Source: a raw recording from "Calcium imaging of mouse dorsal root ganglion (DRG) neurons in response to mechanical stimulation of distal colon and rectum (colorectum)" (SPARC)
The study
The authors keep DRGs ex vivo, still connected to the colorectum, and image sensory neurons while the colorectum is distended, sheared by fluid flow or perfused with chemicals, to characterise colorectal afferents and map them across ganglia.

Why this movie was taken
It is one of many recordings covering several ganglia, mice and stimuli, not chosen for what it shows. It is the L5 DRG of a female mouse (18.2 weeks, saline group). The stimulus, read from the file name, is mucosal shear (20-30 ml/min in the protocol); its onset time is not recorded. VGLUT2 neurons express the calcium sensor GCaMP6f (brighter when calcium rises); only a small share of a ganglion's neurons serve the colon. Top: widefield fluorescence, reduced in size. Bottom: same field, aligned, each spot's rise over its baseline relative to its surroundings (black none, white 6%), lightly smoothed in space and time. It hides field-wide changes; focus shifts, movement or debris can light it up, and rings or crescents when tissue shifts are probably dust. 175 frames, one in 12 of 2100 kept, so brief events can be missed; about 0-35 s, timed from this mouse's other recordings. Scale not recorded.

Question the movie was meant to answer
Do any neurons in this ganglion change calcium during the recording with mucosal shear, and if so which, when and for how long?

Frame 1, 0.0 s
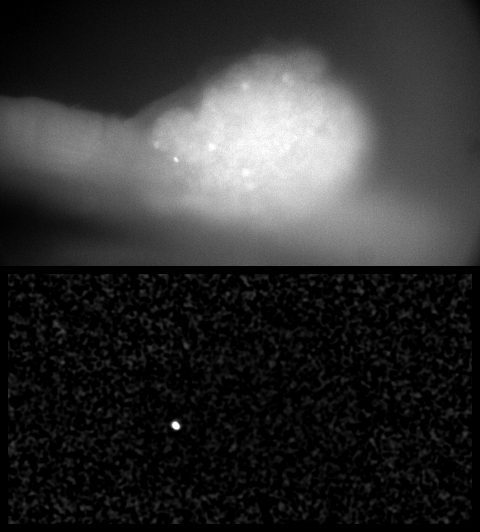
The L5 ganglion houses the cell bodies of pseudounipolar sensory neurons, each sending one axon branch to the periphery and one to the spinal cord. In a colonic afferent, flow across the mucosa should open mechanosensitive channels in its endings; if spikes result, they travel up the axon and can invade the soma, where voltage-gated calcium channels open and GCaMP6f brightens. Somatic signal here is therefore a proxy for firing in the distant gut. In other mouse work, L5 lies outside the main colorectal inflow (largely L6-S1 and thoracolumbar ganglia), so few responders, or none, would be expected.

Most of the ganglion is at its baseline now. The packed VGLUT2 somata give a diffuse glow, and several stand out with steady resting fluorescence, from high sensor expression or resting calcium, yet show no rise in the change map. The exception is one small, compact spot at the ganglion's margin, where it narrows into the nerve or root: it is already well above its own baseline. It could be a neuron caught mid-transient, firing spontaneously or to flow already begun, but its small size and sharpness also allow a bright particle. Its decay or recurrence should help decide, and without a stimulus time it cannot yet be tied to shear.

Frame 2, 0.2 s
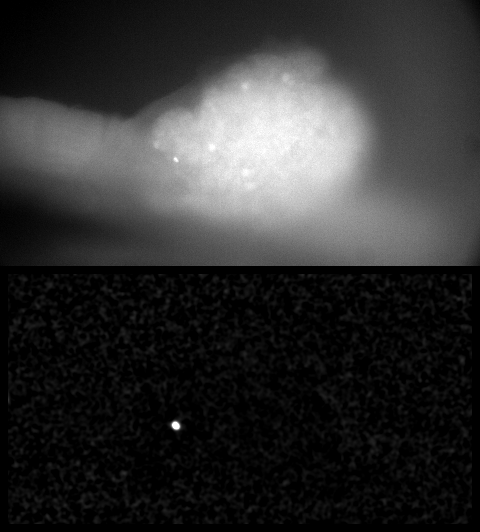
The spot at the ganglion's narrowing margin is still gaining signal: it brightens by roughly 15% in the direct fluorescence over this fifth of a second, although the change map, already at its ceiling, barely shows it. If it is a neuron, calcium is probably still entering faster than it is cleared, so the cell has been caught in the middle of firing rather than in the tail of an old transient. It keeps the same place and compact outline, which argues against something drifting past in the bath, though not against a particle stuck to the surface.

GCaMP6f releases calcium over hundreds of milliseconds, so the signal should outlast each spike and summate with the next. No other VGLUT2 soma rises above its baseline, so there is no sign of a wider volley arriving from the gut.

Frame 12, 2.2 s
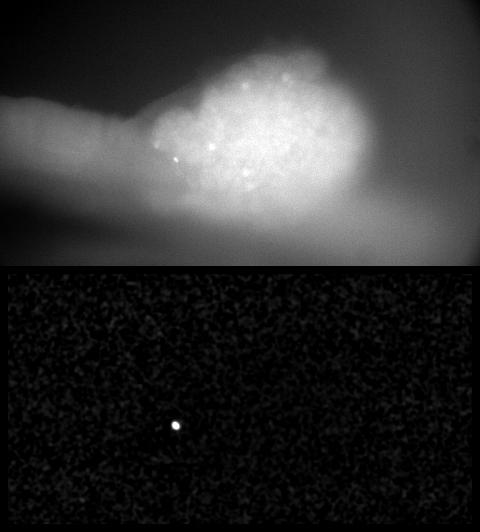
The spot at the ganglion's narrowing margin stays bright for these two seconds but is not steady. In the direct fluorescence it eases by about a fifth between 0.4 and 1.4 s, then climbs again by 1.6 s and stays high to 2.2 s, in the same place and with the same compact outline. In a neuron, such a sag and recovery would mean that calcium entry is uneven but continuing, probably through repeated spikes that refill the soma before pumps and buffers can empty it. The map's ceiling hides most of this.

A non-neuronal source is not excluded. The spot looks smaller and sharper than the neighbouring bright somata, and a particle rocking slightly in focus could also waver. A full decay and a sharp return would be better evidence.

No further VGLUT2 neuron is recruited: the other somata, including those with bright resting fluorescence, stay at baseline. If flow across the mucosa has already begun, it is not driving a detectable burst in the L5 neurons in focus.

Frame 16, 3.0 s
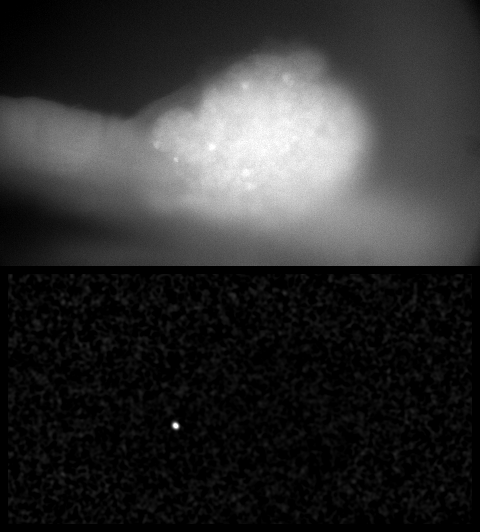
The compact spot at the ganglion's narrowing margin is now losing signal. Its direct fluorescence falls to about half over this interval, and its elevated area shrinks steadily without changing place. If it is a neuron, probably firing has stopped or slowed, and its pumps and buffers are now removing calcium faster than it enters, so GCaMP6f releases its calcium and dims. Its core is still at the map's ceiling, so recovery is incomplete.

Neighbouring bright somata keep their brightness and sharpness, which makes a general focus shift unlikely. A bleaching or slightly tilting particle remains possible, given the spot's small size. A later rise in the same place would favour a neuron.

No other VGLUT2 soma rises, so there is still no recruitment to link to shear.

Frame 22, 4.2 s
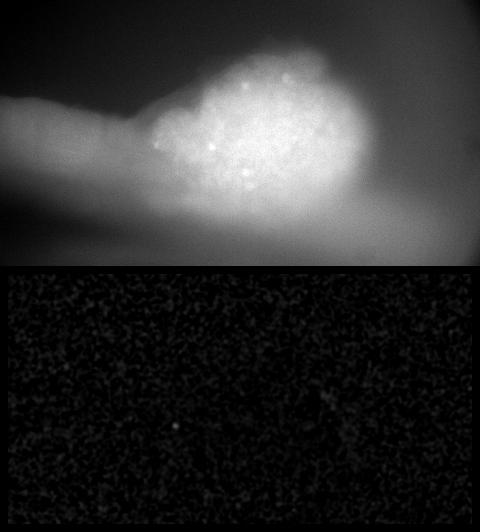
The candidate cell at the ganglion's narrowing margin is returning toward baseline: its signal drops from the map's ceiling to roughly a third of the scale without moving, and in the direct fluorescence it no longer stands out from the surrounding tissue. The fall is steepest in the first half second and then slows. If this is a neuron, calcium entry has probably stopped or dropped sharply, and clearance slows as calcium nears rest, with GCaMP6f's own off-rate adding to the tail.

With the core now below the ceiling, the decay can be followed: it loses about half its height in well under a second, plausible for GCaMP6f after firing ends. Bleaching under constant light would more likely have been gradual from the start, so that explanation weakens. A particle shifting or leaving focus is still possible.

Faint, diffuse traces on the ganglion's far side barely exceed the noise and change position, so I count no recruited neuron there. Nothing yet links the decline to shear.

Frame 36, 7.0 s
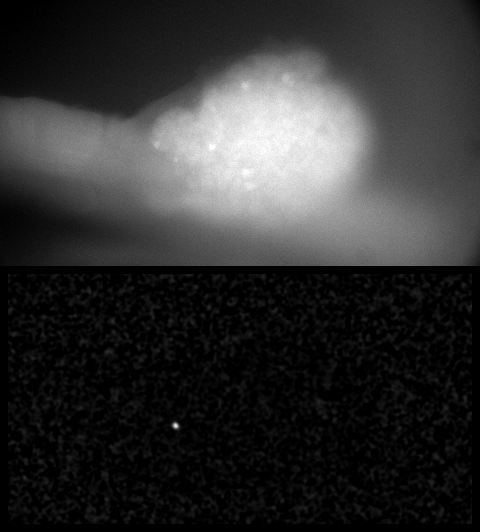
The candidate cell at the ganglion's narrowing margin fires again, which makes it most likely a neuron. Its first transient has decayed almost to background by about 5.6 s. Its signal then jumps within one sampling step at 6.0 s, eases, jumps again at 6.6 s to reach the map's ceiling, and is declining by 7.0 s, always in the same place.

A jump followed by a slower fall is what renewed spiking should produce: voltage-gated channels admit calcium quickly, then pumps and buffers clear it. The two jumps, 0.6 s apart, are similar in size, so each may be one spike or one short burst. Bleaching cannot reverse like this, and a particle rocking in and out of focus is now unlikely because nearby bright somata stay steady. The small profile may be a small-diameter neuron, though a labelled axon segment is possible.

No other soma joins in. One cell firing repeatedly could be spontaneous activity or an intermittent response to flow; without a stimulus time, these transients cannot separate the two.

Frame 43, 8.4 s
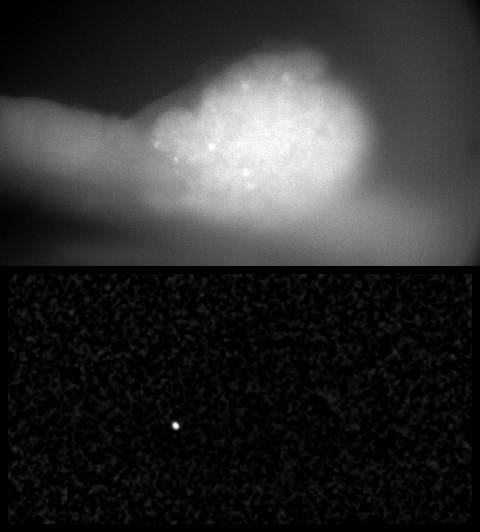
The cell at the ganglion's narrowing margin is firing repeatedly, and each new burst of calcium entry begins before the last has been cleared. Its signal climbs again from 7.0 s to its highest level since the plateau at 7.4 s, falls clearly by 8.0 to 8.2 s, then jumps back to the map's ceiling by 8.4 s. Probably a few spikes, or a short burst, open voltage-gated calcium channels each time, and pumps and buffers lower calcium only partly before the next, so the transients ride on an elevated floor.

With the earlier jumps at 6.0 and 6.6 s, the upstrokes are spaced about 0.6, 0.6 and 1.2 s apart, so the firing is irregular rather than rhythmic. The unsteady opening plateau was probably a denser version of the same discharge.

No other soma rises clearly. Ongoing low-rate discharge would fit spontaneous firing, while irregular drive from flow remains possible; without the onset time of shear, I cannot choose between them.

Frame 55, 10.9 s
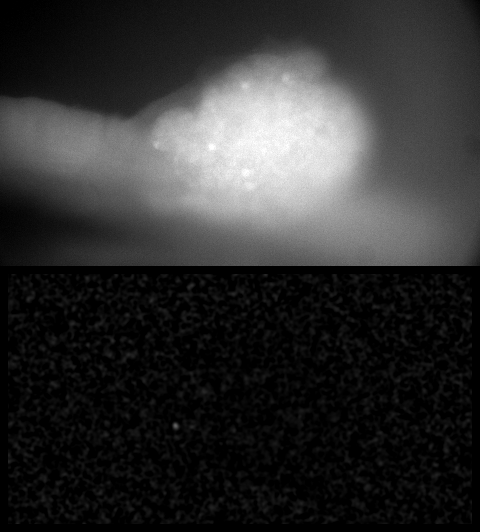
The marginal neuron's calcium builds to its largest load since the opening plateau, and then the cell falls quiet. Its signal is still rising after 8.4 s and peaks near 8.9 s, when it is brightest in the direct fluorescence, as summation would produce if further spikes admitted calcium before the previous load was cleared. A smaller upstroke follows at 9.5 s.

It stays at the map's ceiling until about 10.1 s, then falls to roughly 40% of the scale by 10.9 s with no visible new upstroke. Firing has probably stopped or become sparse, leaving pumps and buffers to lower calcium, much as after the opening plateau.

Two faint sources now appear. One, at the border of the adjacent lobe, begins to rise near 8 s and keeps climbing; another, just inside the ganglion beside the marginal neuron, rises from about 9.5 s. Each gains well under 1% but holds one place for a second or more, so weakly active or out-of-focus neurons are likely. Neither rose during the opening plateau, so they are not stray light from the marginal cell.

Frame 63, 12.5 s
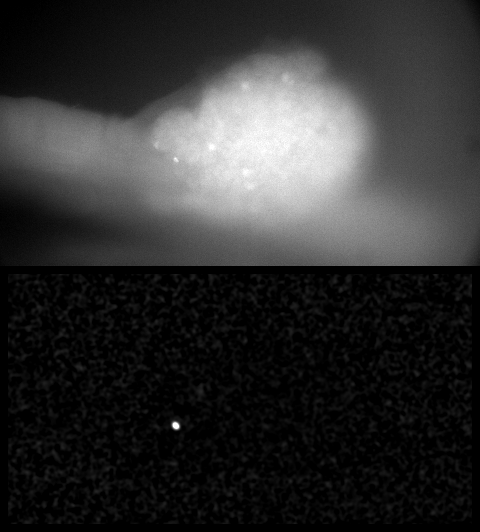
The marginal neuron ends its pause and fires again, just as its calcium nears baseline. Its signal bottoms out at about a quarter of the scale near 11.3 s, jumps by 11.7 s and reaches the map's ceiling by 11.9 s. The direct fluorescence climbs in steps to 12.5 s. GCaMP6f responds to a single spike within roughly a tenth of a second, so a stepwise climb lasting most of a second probably reflects a train whose calcium loads summate.

The quiet gap lasted about 2 s after the 9.5 s upstroke, longer than any earlier spacing, which supports irregular bursts over a steady rhythm.

The faint source at the border of the adjacent lobe reaches its full height by about 11 s and stays there, and the one beside the marginal neuron remains raised. Both are weak but hold their places, so I count them as probable second and third active neurons. A third faint source, deeper in the ganglion body, has begun to creep up. Several cells rising within a few seconds would suit a shared stimulus, but the marginal neuron was already firing before them, so its bursts cannot simply be assigned to it.

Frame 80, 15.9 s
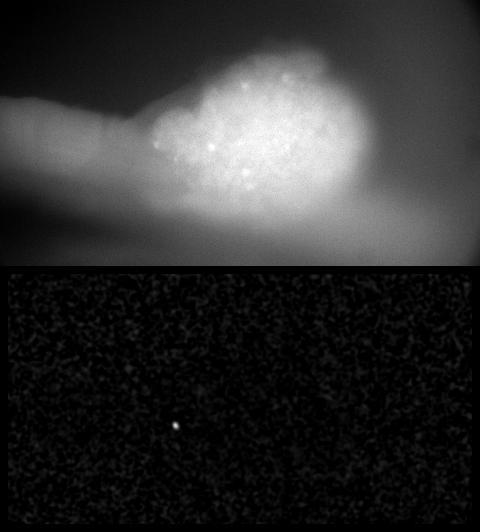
The marginal neuron keeps its calcium high for about 3 s by firing again and again, then begins to recover. Its signal is strongest around 12.5 to 13.3 s and eases by 13.9 s, but the direct fluorescence then shows fresh upstrokes at 14.1, 14.7 and 15.1 s. Each is followed by a partial fall, so repeated calcium entry, roughly balancing clearance, holds the map at its ceiling until about 15.5 s. By 15.9 s it has slipped just below the ceiling.

The faint source at the border of the adjacent lobe stays raised throughout, by about 0.7% of its own fluorescence, and the one beside the marginal neuron also remains up. The source deeper in the ganglion body strengthens, and a fourth, elsewhere in the body, appears from about 13 s. These slow, low plateaus lack the sharp jumps of the marginal cell, as expected of weakly firing or deeper neurons seen through blur. Their staggered appearance within about 5 s fits a drive shared by several afferents, probably flow, though its onset is not marked. The marginal neuron was firing before any of them.

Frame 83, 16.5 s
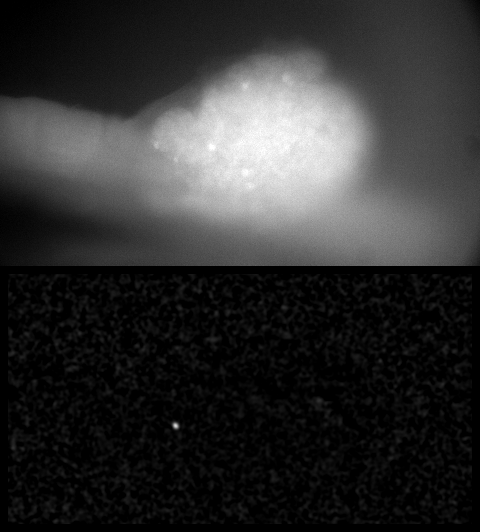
The marginal neuron's recovery is interrupted by another pulse of calcium entry. Its signal, just below the map's ceiling at 15.9 s, is back at the ceiling at 16.1 and 16.3 s, then slips to about its starting level by 16.5 s. The direct fluorescence jumps and fades with it, by about as much as at 6.0 s.

One or a few extra spikes would explain a rise this small and short: voltage-gated channels top up the calcium, and pumps and buffers remove about the same amount within a few tenths of a second. This continues the sparse firing that has been holding calcium high.

The faint source at the border of the adjacent lobe is now losing signal, while the weak ones elsewhere in the ganglion remain raised. The marginal neuron's top-up has no counterpart in them, so the cells are not firing in lockstep.

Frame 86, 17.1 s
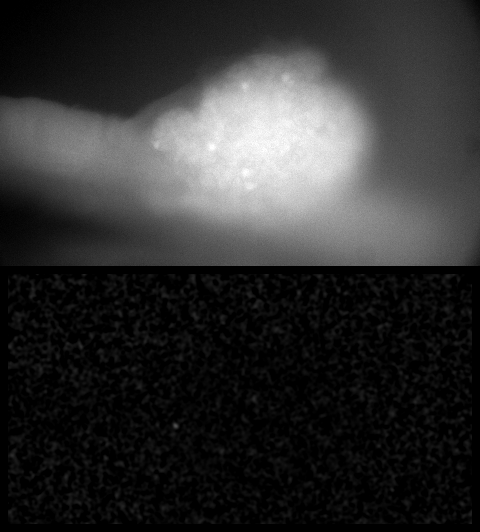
The marginal neuron has now probably stopped firing, or nearly so, and is clearing its calcium without interruption. Its signal falls at every step, from just below the map's ceiling at 16.5 s to roughly a third of the scale at 17.1 s, and the cell no longer stands out in the direct fluorescence. With little new entry through voltage-gated channels, pumps and buffers bring calcium down and GCaMP6f dims with it.

The signal halves in roughly 0.4 to 0.5 s, similar to the fall after the opening plateau. At that rate, the peak near 13 s, two to three times the ceiling in the direct fluorescence, would have left the ceiling well before 15 s by clearance alone, so continued spiking held it there.

The faint source at the border of the adjacent lobe and the one beside the marginal neuron also drop to baseline by about 17 s. Three cells falling quiet within about a second may share a drive that has changed, but coincidence is possible. The weak sources deeper in the ganglion body stay raised, so any such drive has not ended for all of them.

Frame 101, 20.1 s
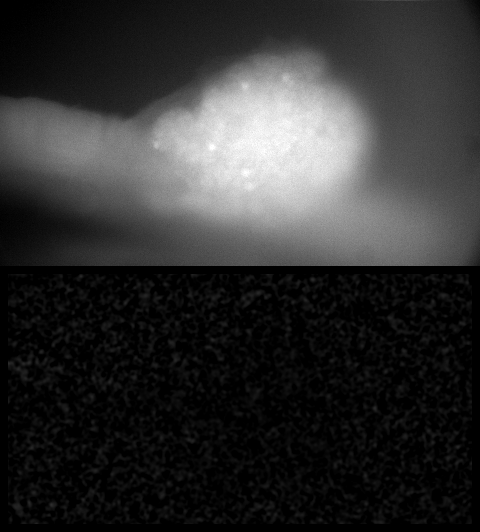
The marginal neuron clears its remaining calcium and falls silent, in its longest quiet spell so far. Its signal, about a third of the scale at 17.1 s, is close to baseline by 17.7 s, within the noise by about 18.3 s, and shows no new rise through 20.1 s. Firing has stopped or fallen to spikes too sparse to lift GCaMP6f above the noise. Neighbouring bright somata remain visible in place, which argues against the cell simply leaving focus. After such discharge, calcium-activated potassium channels or sodium-pump hyperpolarisation could hold the neuron below threshold, but that is a guess; its drive may simply have ended.

The ganglion itself is not silent. The two weak sources in its body are near their strongest around 17 to 18 s, raised by about 0.7%, and stay above baseline afterwards. One of them lies where a weak source also rises at a similar time in another shear recording of this ganglion, but in neither of two distension recordings, so it is probably a neuron driven by flow. Its continued signal suggests that flow outlasts the marginal neuron's bout, and weakens the case that shear drove that bout.

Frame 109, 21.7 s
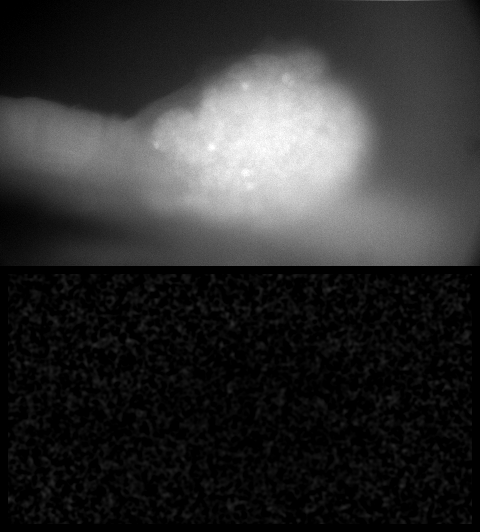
The marginal neuron stays silent, while one weak source in the ganglion body keeps its calcium slightly raised, by about half a percent, through these 1.6 s; the other is now close to the noise. Low, prolonged elevation of this kind would suit slow, sustained firing in a neuron that is deep or out of focus. The bright resting somata keep their places and sharpness, so loss of focus is an unlikely reason for the marginal cell's quiet.

The marginal cell has now been at baseline for about 4 s, far longer than its return to baseline between the first two transients. Because GCaMP6f would have reported a burst like the earlier ones, sustained firing has probably stopped; isolated spikes could still go unseen. It could have adapted to steady flow, but a spontaneously active cell could equally be between bouts. Only the length of the silence and any resumption can say whether this is a pause.

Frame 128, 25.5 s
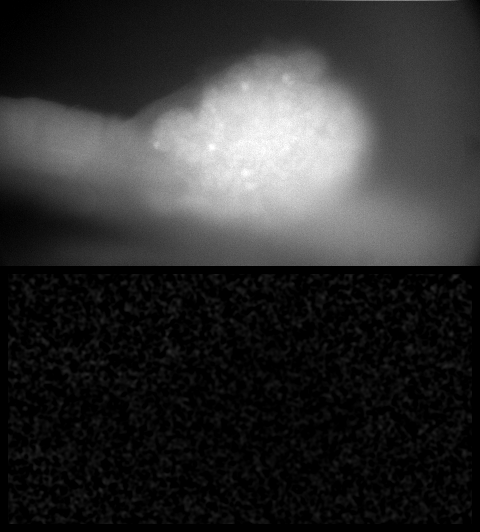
The marginal neuron shows no new calcium rise for nearly four more seconds, but the ganglion still holds weak activity. The two faint sources in its body wax and wane: one dips to baseline near 23.5 s and begins to return, while the other peaks at about that time. Because they do not move together, a change in illumination or focus shared by the field is an unlikely cause. Weak, intermittent firing in two separate neurons fits better. The bright resting somata hold their positions and sharpness.

The marginal neuron has now been silent for about 8 s, roughly four times its longest gap between upstrokes while it was active. This looks less like another short pause and more like the end of a bout of about 17 s. Either its drive has stopped, or its endings or spike-generating membrane have become less excitable; isolated spikes below the noise remain possible. If the weak sources report flow, the marginal neuron's bout does not match it in start or end, which favours spontaneous firing, although adaptation is not excluded.

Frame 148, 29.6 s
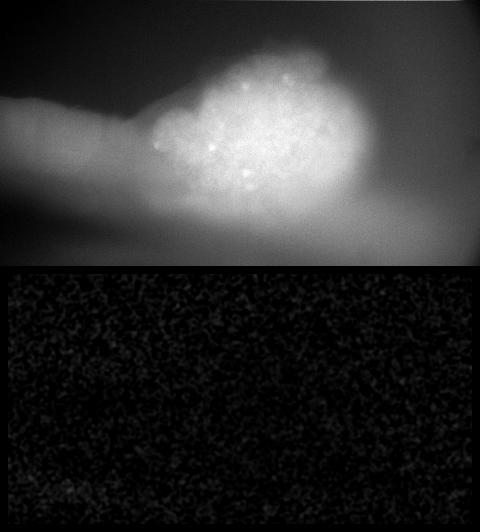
The marginal neuron admits no detectable calcium for another four seconds, while the two weak sources in the ganglion body remain active at first and then stop. Both are raised again between about 26 and 28 s and are back at baseline by about 29 s. Two separate cells ending within roughly a second suggests that a common drive, probably the flow, has ceased, though the stimulus times are not recorded.

A faint, diffuse patch at the end lies in the dim area beneath the nerve, away from the somata. It accompanies the onset of a brief dimming of the whole field, so I do not count it as a neuron.

The marginal neuron has now been quiet for about 12 s, which strengthens the view that its bout ended rather than paused. Its calcium stays at baseline with no slow upward drift, so the long discharge left no lasting load that this sensor can detect. The quiet is not yet as long as the bout, so slow alternation between firing and rest remains possible.

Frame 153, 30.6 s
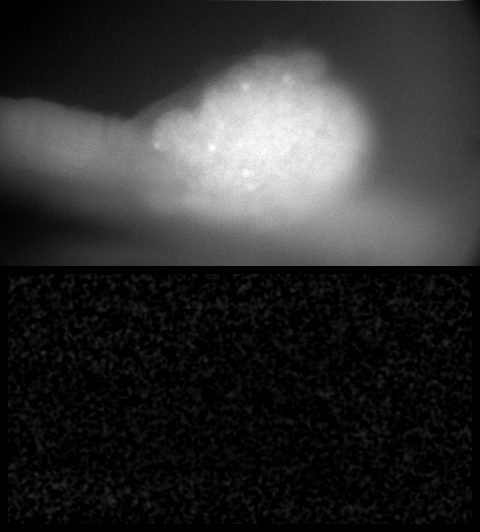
The L5 ganglion is now quiet: the marginal neuron has shown no detectable calcium entry for about 13 s, the weak sources in the ganglion body stay at baseline, and the bright resting cells stay in place.

The whole field dims by about 3% and mostly recovers within this second, in tissue and empty bath alike, so illumination has dropped rather than calcium in the neurons. A faint, elongated band along the edge of the nerve or root appears and fades with it, as does the diffuse patch beneath the nerve. An incoming axonal volley would be expected to follow the bundle itself and would not darken the bath, so neither mark is counted as neural activity.

The dimming could hide a weak response for a moment, but a burst like the marginal neuron's earlier ones would still stand out. The extra second does not separate an adapted or ended response from spontaneous bouts in that cell.

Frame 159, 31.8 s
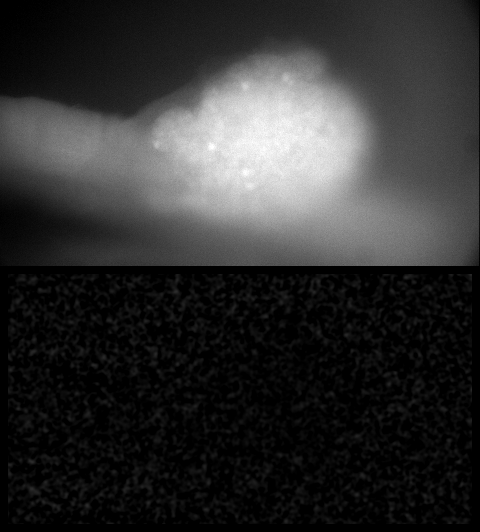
The L5 ganglion did not visibly change over this 1.2 s. No VGLUT2 soma shows a calcium rise that outlasts the flicker of the change map, and the bright resting somata stay sharp and in place, so their steady glow still reflects sensor level or resting calcium rather than new firing. The weak sources in the ganglion body have not returned since about 29 s. The marginal neuron has now gone about 14 s without a detectable transient, so its pumps and buffers are holding calcium at rest, with at most isolated spikes below the noise.

The field is close to its earlier brightness again and the band along the nerve edge has not returned, as expected if it came from the illumination. The marginal neuron's silence is now approaching the length of its visible bout, which still fits adaptation, a lost drive or rest between spontaneous bouts.

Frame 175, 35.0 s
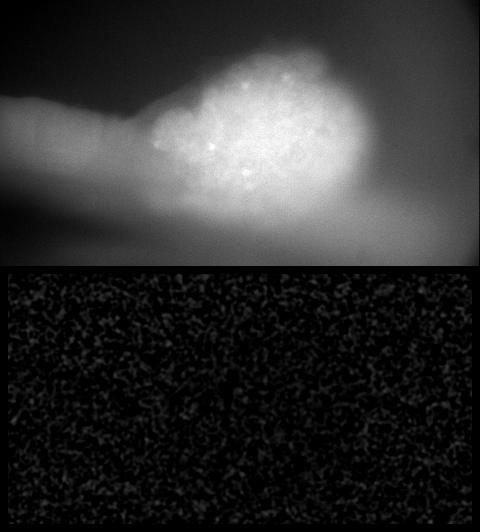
The L5 ganglion ends the recording silent: the marginal neuron shows no detectable calcium entry and no other VGLUT2 soma leaves baseline, while most of the bright resting somata stay visible in place. The slightly stronger speckle at the very end covers tissue and empty bath alike, so it is noise, probably from smoothing at the end of the record, rather than a ganglion-wide calcium rise.

The marginal neuron has now been quiet for about 17 s, as long as its visible bout. It changed calcium strongly, in repeated transients from before the first frame until about 17.7 s. Four faint sources also rose, from about 8 to 13 s, and returned to baseline by about 17 s (two) or 29 s (two). The faint ones are the better candidates for shear, because one of them rises at the same place and a similar time in another shear recording of this ganglion. The marginal neuron began earlier, stopped in mid-window, and fires in similar bouts in a distension recording, so spontaneous discharge is more likely for it. Marked flow onsets would test both readings.

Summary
L5 sensory neurons carry signals from the periphery to the spinal cord. Spikes from the endings can invade the soma and open voltage-gated calcium channels; GCaMP6f reports that calcium until pumps and buffers clear it. Here one small profile at the ganglion's narrowing margin, probably a neuron, fired strongly. Its calcium was already high at 0.0 s, fell from about 2.4 s and was close to baseline by 5.6 s. New upstrokes came at 6.0, 6.6, 7.2, 8.4, 9.5 and 11.7 s, many before the previous load had cleared, so calcium summated to peaks near 8.9 and 12.5–13.3 s. Further upstrokes at 14.1, 14.7, 15.1 and 16.1 s kept it high. It was near baseline by 17.7 s and stayed silent to 35 s. Four faint sources, each gaining under 1%, also rose: one at the border of the adjacent lobe (about 8–17 s), one beside the marginal neuron (9.5–17 s) and two in the ganglion body (about 10–28 s and 13–29 s, waxing and waning). A field-wide dimming near 30 s was illumination.

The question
Partly answered. The marginal neuron changed calcium from before recording to about 17.7 s (frames at 0.0, 7.0 and 15.9 s active; 25.5 and 35.0 s silent). Four probable weak or out-of-focus neurons changed between about 8 and 29 s. Flow onset is not recorded, so shear is not proved. The weak sources are the better candidates: one of those in the ganglion body rose at the same place from about 12 to 25 s in another shear recording of this ganglion and in neither of two distension recordings. Responders in shear recordings from two other mice began at about 7 to 13 s or later. The marginal neuron fits shear poorly: it fired earlier, stopped while weak sources continued, and fires in irregular bouts in a distension recording too. Brief or ganglion-wide changes could be missed.

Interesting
1. L5 may hold a few weak shear responders. This is unexpected: of 791 colorectal afferents mapped this way, seven were in L5, and all responded only to noxious distension (PMC6513768). Confidence is moderate that the signals are real, lower that they are colonic afferents. Repeated shear with marked onset, refocusing on each source, and tracing from the colon would test it.

2. The marginal neuron's upstrokes often have similar size, as if each were one spike or a fixed short burst, and its bouts recur under another stimulus. Spontaneous discharge is my preferred reading, with moderate confidence; a neuron sensitive to both distension and flow is possible. Long unstimulated baselines, and cutting the colonic nerve, would separate these.

3. The late signal halved in about 0.4–0.5 s, which fits the 1–2 s return reported for DRG somata (PMC6513768), so clearance does not require an axon. The profile is still smaller than neighbouring bright somata. Confocal imaging at full frame rate would settle soma or axon segment.

